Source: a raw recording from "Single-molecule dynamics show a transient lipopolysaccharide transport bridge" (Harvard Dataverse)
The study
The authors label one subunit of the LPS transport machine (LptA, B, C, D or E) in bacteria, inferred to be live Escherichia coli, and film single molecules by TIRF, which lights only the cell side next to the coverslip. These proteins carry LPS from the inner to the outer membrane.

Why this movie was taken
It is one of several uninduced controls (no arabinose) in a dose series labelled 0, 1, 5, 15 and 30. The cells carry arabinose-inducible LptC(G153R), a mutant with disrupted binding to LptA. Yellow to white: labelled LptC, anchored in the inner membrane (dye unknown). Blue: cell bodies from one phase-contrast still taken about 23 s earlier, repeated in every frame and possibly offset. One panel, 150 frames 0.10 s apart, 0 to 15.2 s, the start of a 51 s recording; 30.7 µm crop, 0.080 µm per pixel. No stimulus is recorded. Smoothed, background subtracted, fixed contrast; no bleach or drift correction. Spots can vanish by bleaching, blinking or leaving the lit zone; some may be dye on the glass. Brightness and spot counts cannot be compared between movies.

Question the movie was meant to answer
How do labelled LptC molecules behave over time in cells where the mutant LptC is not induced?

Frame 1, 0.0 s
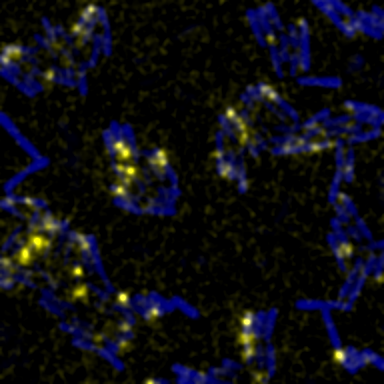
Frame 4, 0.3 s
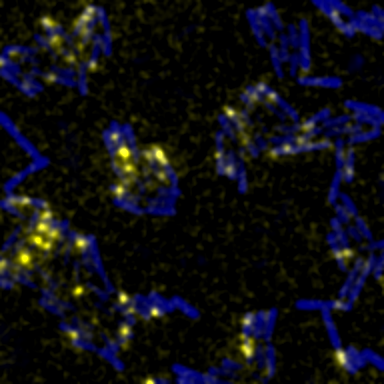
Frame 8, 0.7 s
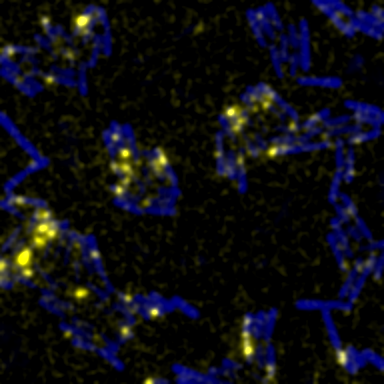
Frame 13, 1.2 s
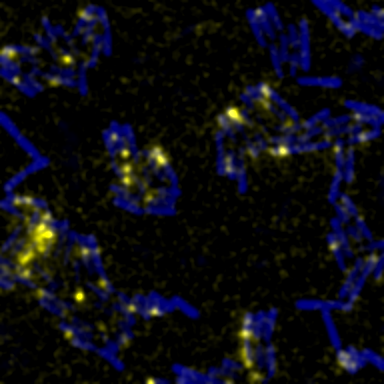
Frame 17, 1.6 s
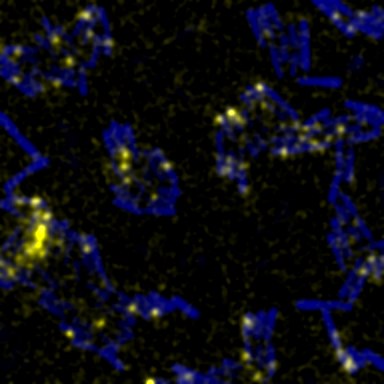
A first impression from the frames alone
The crowded signal keeps resolving into the same four or so stations, about 1.2-1.5 µm apart. The notes treat this region as shifting, overlapping molecules with an occasional fixed pair. Across the contact-sheet close-ups, peaks return to nearly the same places. A lower-middle place is lit at 0.0-0.8, 3.3-3.5, 4.7, 5.6, 6.3-7.9, 10.6-11.6 and 12.5-15.2 s, by eye mostly within 0.1-0.3 µm. A place about 1.3 µm up the row recurs through most of the movie, a third about 1.5 µm beyond it recurs at 0.7, 2.1-2.2, 6.3-8.8 and 14.9-15.2 s, and a lower one recurs at 3.9-4.7 and 11.6-13.1 s. Between visits the same region is a streak or patch (3.0, 8.8, 9.9 s). Inference: mobile LptC may pass among a few preferred places, such as bridge-rich zones. The row could also cross several side-by-side cells, each showing its best-lit spot, or contain stuck dyes.

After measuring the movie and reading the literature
Bright row spans several cells, not four stations
Bright spots in this crowded corner do return to four similar places, but the row crosses three separate bodies in the cell image, and within the one short cell that holds two of the places, free movement or only a weak preference fits better than strong fixed stations.

What could not be tested comes first: there is no membrane stain, no partner label, no unsaturated raw data, only 15 of the 51 s, and the source paper could not be opened. The finding rests on one row.

LptC is anchored in the inner membrane and is thought to move until it joins a bridge to the outer membrane. Places to which many LptC molecules return would suggest bridge-rich zones. The first reader saw four in a crowded row.

The four places are real as places of frequent light. The time mean and the summed peaks show them about 1.2-1.4 µm apart, and a peak lies within 0.2 µm in 81-100% of the frames the reader named.

The row, however, crosses three bodies in the phase image: the signal drops to zero twice along it. Only two of the four places share a body. Most of the even spacing therefore depends on how neighbouring bacteria lie. The phase still is 23 s old and thresholded, so this is likely (about 85%) and not proved.

Within the shared short cell, the two places form one ridge with a 14% dip. The upper one wanders over 0.56 µm, and the midpoint is occupied in 40% of frames. I simulated molecules moving freely in such a cell, matched by hand to brightness and persistence. Two or more maxima appear in 53-61 of 100 runs, with a dip and spacing like the data in 14-18. Strong stations, with 20-50% of molecules bound, match in only 5, 2 and 0 of 100. Weak stations with 10% bound match in 32, about twice as often as free movement, and give a peak as steady as the lower one in 67 against 17-19. That counts against a purely free reading, although the stations were put where the data had peaks.

The lower place also holds a spot for the last 28 of 28 frames within 0.05-0.09 µm SD, often saturated; in a line measure the longest stay is 14 frames, which is unremarkable. One bridge-bound molecule, overlap or stuck dye could do this.

On ten other bright lines in six movies, 1 of 18 gaps falls in 1.2-1.5 µm, though 8 fall in 1.0-1.6, and 7 of 10 lines keep one steady maximum.

Could the display produce it? Yes in large part: TIRF projection of crowded neighbours, time averaging, blur that merges molecules closer than roughly 0.6-0.8 µm, and clipping all favour separated maxima.

The nearest paper opened reports LptD islands. What is left as new is only a possible weak return of LptC to a place in one cell. Shared stations are not supported.

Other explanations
(a) Weak preferred places holding about 10% of molecules in the S1-S2 cell, including ordinary bridge-bound immobile LptC at S1: about 30%. It fits a check about twice as well as free diffusion, with more free choices. Against: 1 cell, and S2 wanders.
(b) Strong stations (20% or more bound): about 3%; 5, 2 and 0 of 100 runs match.
(c) Dye on the glass at S1: about 7%. Such spots are seen off-cell; S1 is occupied within 0.2 µm in only 42-44% of the first two thirds. No blank-cell control.
(d) A regular 1.2-1.5 µm biological period: about 2%. It crosses phase gaps, and 1 of 18 gaps elsewhere falls in the range.
(e) Drift or repeated frames: excluded.
(a)-(c) concern the S1-S2 cell only and can coexist with part A.

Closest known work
Nearest opened: PMC11912417. LptD forms islands randomly distributed in the E. coli outer membrane by 3D-SIM. Same: clustered LPS-export sites. Differs: LptD, antibody label, no recurrence in time and no micrometre spacing. Left as new: only a weak, unproved return of LptC to one or two places in one cell.
PMC4768149 (opened): AcrB foci are stationary with TolC, mobile without it. Same: an inner-membrane protein pinned by an outer-membrane partner. Differs: another machine.
PMC5147803 (opened): TonB and FepA confined diffusion, with simulations on a curved cell and finite exposure.
PMC4276291 (opened): a model inner-membrane protein in mobile foci under TIRF.
PMC11898776 (opened): new LPS along the cylinder and at septa, not old poles; bulk label, not LptC.
PMC10842706 (not openable): the source paper; contents unchecked.

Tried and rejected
Drift, repeated frames and phase offset: do not explain the recurrence. A common spacing on 10 other lines: not found. Strong stations: rejected in simulation. Free diffusion as the sole explanation: not rejected, but weak stations fit about twice as often. The earlier match of 0.56 to 0.60 µm compared unlike measures and is withdrawn. Could not be run: the full 51 s sum, a membrane stain, LptD or LptE co-imaging, and unsaturated raw data. Lines in other movies were hand-drawn on bright regions and are not a sample.

